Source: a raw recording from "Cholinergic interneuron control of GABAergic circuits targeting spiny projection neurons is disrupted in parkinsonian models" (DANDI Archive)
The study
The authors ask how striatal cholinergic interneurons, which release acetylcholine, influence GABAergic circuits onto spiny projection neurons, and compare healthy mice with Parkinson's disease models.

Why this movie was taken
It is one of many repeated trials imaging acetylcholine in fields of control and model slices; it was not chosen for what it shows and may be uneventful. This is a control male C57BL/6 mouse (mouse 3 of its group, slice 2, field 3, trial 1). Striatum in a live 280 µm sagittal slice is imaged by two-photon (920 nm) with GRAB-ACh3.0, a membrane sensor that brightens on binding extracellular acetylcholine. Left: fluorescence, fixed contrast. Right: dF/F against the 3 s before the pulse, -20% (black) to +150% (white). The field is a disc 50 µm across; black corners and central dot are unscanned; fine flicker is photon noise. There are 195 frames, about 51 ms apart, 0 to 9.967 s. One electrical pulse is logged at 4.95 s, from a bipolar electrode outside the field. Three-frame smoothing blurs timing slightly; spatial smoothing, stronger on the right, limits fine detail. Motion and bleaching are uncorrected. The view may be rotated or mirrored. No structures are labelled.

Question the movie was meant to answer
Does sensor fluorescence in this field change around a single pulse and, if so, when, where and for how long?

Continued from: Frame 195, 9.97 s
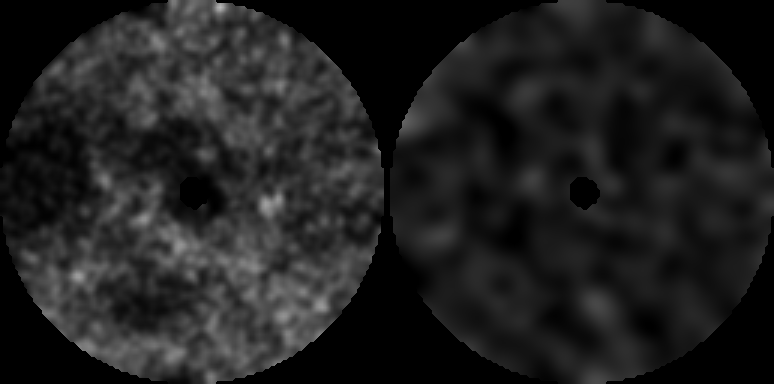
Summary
Cholinergic interneurons spread branching axons through the striatal neuropil, where released acetylcholine acts on muscarinic and nicotinic receptors until acetylcholinesterase breaks it down. GRAB-ACh3.0 reports this extracellular acetylcholine. From 0 to about 4.83 s the neuropil showed no field-wide release. One patch at the rim brightened for about half a second (1.05-1.5 s), from an unresolved cause, and unsynchronised tonic release could have gone unseen. Around the 4.95 s pulse, the sensor brightened across the neuropil. It rose from 4.88 s, slightly early because of smoothing, to a typical 80% above baseline at 4.98-5.03 s, with 100-120% in bright neuropil and more in a few rim patches. It fell to half by about 5.17 s, was 10-20% at 5.39 s and was near baseline by 5.81 s. This fits one synchronous volley from many cholinergic axons, probably ended by enzymatic breakdown and sensor unbinding. Sensor-poor gaps, some probably cell bodies, responded weakly throughout. The tissue also shifted by about 0.25 µm at the pulse and drifted back over a few seconds. From 6.3 s to the end, the neuropil showed no second volley or clear dip, only a slow dimming of a few percent across the trial that is probably bleaching.

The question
Yes: sensor fluorescence changes once across the field, in step with the pulse. The movie answers this clearly for this trial. Flat views through 4.83 s, the rise at 4.88-4.98 s, the peak near 4.98-5.03 s and the fall from 5.09 to 5.81 s show it. The response fills the neuropil but is weak in the dark gaps and around the small bright spot. It lasts roughly 0.5-0.9 s, with noise hiding its end. Movement does not explain it: the shift is tiny, allowing for it leaves the average response unchanged, and it outlasts the signal. Exact onset is only partly resolved because of smoothing. The centre-to-rim order is probably scan timing, because the same order appears at a similar distance from the centre in other clearly responding fields. Fields in two other control mice reached only about 15-25%, so this response size should not be taken as typical. One control trial cannot address the Parkinson's comparison or GABA circuits.

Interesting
First, neuropil beyond the lower gap and a point near the rim stayed brighter than their surroundings through the decay, still near 25-30% at 5.55 s when most neuropil was near 10%. Release sites may be denser there, or clearance slower, but the tissue shift accounts for part of the strip's excess and a focus change could raise both. Confidence is low. Averaging repeated trials with movement correction, saturating the sensor with acetylcholine and staining for cholinergic terminals would separate these.

Second, the small bright spot persisted while its patch responded weakly and fell to baseline early (4.93-5.19 s), even after allowing for the shift. It is probably autofluorescent material or sensor trapped inside a cell. Confidence is moderate. Spectral imaging, unlabelled slices and applied acetylcholine would test this.

Third, the signal fell to half about 0.2 s after the pulse, with an early time constant near 0.2 s and a slower tail nearer 0.3 s, and no detectable second volley or later dip. Fast clearance is likely to matter, since inhibiting acetylcholinesterase lengthened GRAB-ACh3.0 transients in other striatal slices (PMC13449880). Autoreceptor restraint is possible, and a short pause in tonic firing could be hidden. Confidence is high for the single transient, low for mechanism. Cholinesterase inhibitors, release-autoreceptor or nicotinic blockers, and interneuron recordings would help; muscarinic drugs need care because they may block the sensor.

